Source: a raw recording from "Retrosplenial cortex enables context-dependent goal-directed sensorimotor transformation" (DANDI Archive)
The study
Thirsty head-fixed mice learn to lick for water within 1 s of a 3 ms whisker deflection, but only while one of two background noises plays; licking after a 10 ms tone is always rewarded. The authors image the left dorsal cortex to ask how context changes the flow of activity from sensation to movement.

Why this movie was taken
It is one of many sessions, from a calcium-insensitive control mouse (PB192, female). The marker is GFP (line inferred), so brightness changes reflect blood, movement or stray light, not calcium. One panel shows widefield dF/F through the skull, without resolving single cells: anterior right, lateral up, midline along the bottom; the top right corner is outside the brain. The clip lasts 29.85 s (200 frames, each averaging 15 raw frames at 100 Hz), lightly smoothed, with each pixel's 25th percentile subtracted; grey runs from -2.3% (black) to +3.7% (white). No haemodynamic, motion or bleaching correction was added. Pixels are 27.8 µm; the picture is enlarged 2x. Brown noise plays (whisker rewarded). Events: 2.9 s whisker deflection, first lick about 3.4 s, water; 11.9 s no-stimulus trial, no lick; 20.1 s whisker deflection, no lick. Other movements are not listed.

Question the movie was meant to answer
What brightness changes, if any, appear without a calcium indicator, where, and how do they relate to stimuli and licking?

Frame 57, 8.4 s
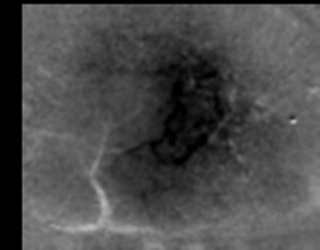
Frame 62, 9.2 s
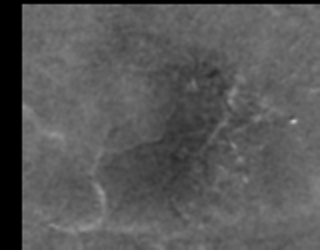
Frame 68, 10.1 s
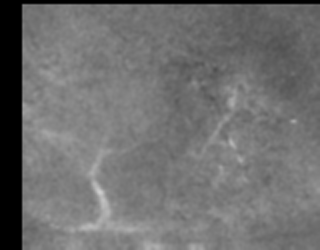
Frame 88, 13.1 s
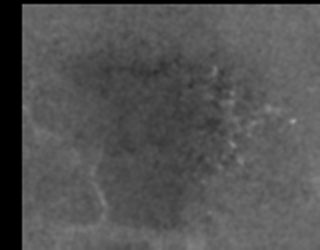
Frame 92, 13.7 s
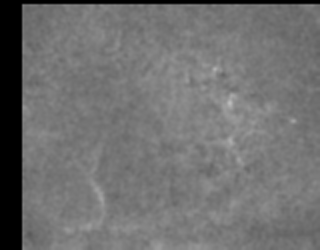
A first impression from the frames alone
Filling and draining stop at the same vessel-lined border, and contrast across it reverses. Seen: at 7.7-9.3 s tissue anterior to the kinked branch is dark and tissue just posterior is pale, with an abrupt edge along the branch. From about 18.8 s, and clearly at 25.1, 26.4 and 28.9 s, the anterior side is pale and the posterior side darker, with the edge in the same place. Diffuse neural drive or scattered light would be expected to give a graded edge. Inference: the branch may mark the limit of a perfusion territory, so blood signals would follow vascular supply rather than cortical areas. An areal border between mouth and whisker cortex lying by chance under the vessel is the main alternative. The notes do not describe this border.

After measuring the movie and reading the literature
Blood-signal edge only partly follows a surface vessel
In a mouse with no calcium sensor, blood darkens and then clears from a patch of cortex after licking, but the patch's back edge is mostly gradual and hugs the suspected vessel on only one of three stretches, so neither a blood-supply frontier nor a body-map border is proved.

The tests that would decide the cause, a blood-flow map and mapped area borders in this mouse, could not be run; the cause below is inferred.

After the mouse licks, the centre of its left dorsal cortex darkens, recovers over several seconds and ends brighter than the tissue behind. The first reader saw this patch stop at a kinked surface vessel, with contrast reversing across it, and proposed the limit of a perfusion territory.

The reversal is real, in one episode. Anterior minus posterior brightness goes from +0.8% before the lick to -1.2% at 6.6 s, crosses zero near 12-13 s and settles near +0.6 to +1.0%, against noise of 0.06%. The positive state preceded the lick, so this is one dip and recovery, larger anteriorly. Each pixel's 25th percentile sets the sign. Averaging and smoothing would blur an edge, not make one; clipping affects 16% of central pixels at the deepest dip but 0.4% in the frames used.

The edge is as described on one of three segments. Along the medial part, the fitted step stays about 7 px beyond the vessel in both polarities. Along the upright part, brightness fades over some 30 px, centred 9-23 px behind the vessel. Along the lateral extension there is no tissue step, only the vessel's own changing line. In a second session of this mouse the step was broad and offset.

Vessels or areas? In PB192 the half-level border does not lie on vessels more than displaced copies do, even after suppressing the vessels' own signal. Across movies 1 of 11 border tests found such coincidence, PB191's mouth border, strongly. That goes against a general territory rule but leaves a local one open. The areal account is not proved either. Only 7 of 18 fast limb calcium events in two indicator mice have a border within 10 px of the medial line, and 7 of 22 mouth events near the upright line. The PB192 patch never matches another mouse's map best at its true position, in 8 comparisons.

I therefore infer only movement-related blood-volume change, larger in central sensorimotor cortex than behind it, whose graded margin looks sharper beside a reactive vessel. That is known in kind: arteries inside forelimb/hindlimb cortex dilate more during locomotion than those just outside (PMC7556878), and GFP brightness changes through haemodynamic occlusion (PMC12119086). The source paper uses GFP mice as controls for evoked activity and, in the passages searched, does not discuss blood borders. What is left as new is a margin near a vessel on one segment in one clip.

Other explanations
1. Perfusion-territory limit marked by the branch (about 15%). For: near, stationary edge on the medial segment; PB191's mouth border lies on vessels (p = 0.002; p < 0.001 after vessel suppression; 1 of 11 tests, uncorrected, passes a correction for 11); PB200 trends (p = 0.07-0.10). Against: 2 of 3 segments fail, session 2 offset, no excess in PB192. Flow untested, so not excluded.
2. Optical only: vessel line and its halo on a smooth blood-volume gradient that follows neither areas nor territories (about 20%). For: separate vessel line of 0.2-0.7% in PB192 fits; displacement test fails to place the patch on areas. Against: medial step stays with the same centre in both polarities.
3. Motion (under 3%): emboss at frames such as 23 and 128, but contrast changes smoothly over about 8 s.
4. Percentile baseline: explains the sign only.

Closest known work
Nearest: PMC7556878 (opened): states, citing Gao et al. 2015 (not opened), that pial arteries inside the histologically reconstructed forelimb/hindlimb S1 dilate substantially more during locomotion than arteries just outside. Same: movement-evoked dilation that differs across a border next to whisker cortex. Differs: locomotion, two-photon diameters, histology. Left as new here: only one GFP widefield clip with a margin near a vessel on one segment.
PMC12119086 (opened): GFP brightness changes at behaviour through haemodynamic occlusion, heterogeneous over cortex; V1 and ACC, no S1 border.
PMC6026131 (opened): pial arterioles reconstructed against barrel, forelimb and hindlimb cortex; anastomoses denser near hindlimb cortex; no functional edge.
PMC8270975 (opened): neurovascular timing along single arbors; no territory edge.
PMC11931294 (abstract only): early locomotion-induced decrease in large veins; bears on the bright posterior vein.

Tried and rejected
My earlier stronger claim, that the margin follows the body map, rested on seed maps and one RD056 flash. Counting all fast calcium events (7 of 18 limb, 7 of 22 mouth near the line) and testing displaced copies (zero shift never best in 8) did not bear it out, so it was narrowed. PC2 maps: dominated by motion and the large vein in PB192. First session registration failed (r = 0.16); ridge matching gave 4 px down, 1 px right, r = 0.85, so a check's session-2 edge positions are not quoted. Step fits with a free slope were degenerate medially, refitted without slope. Several call-27 fits in other mice hit bounds or have tiny steps and are not used. Searches for vascular territories limiting hyperaemia found no direct match.

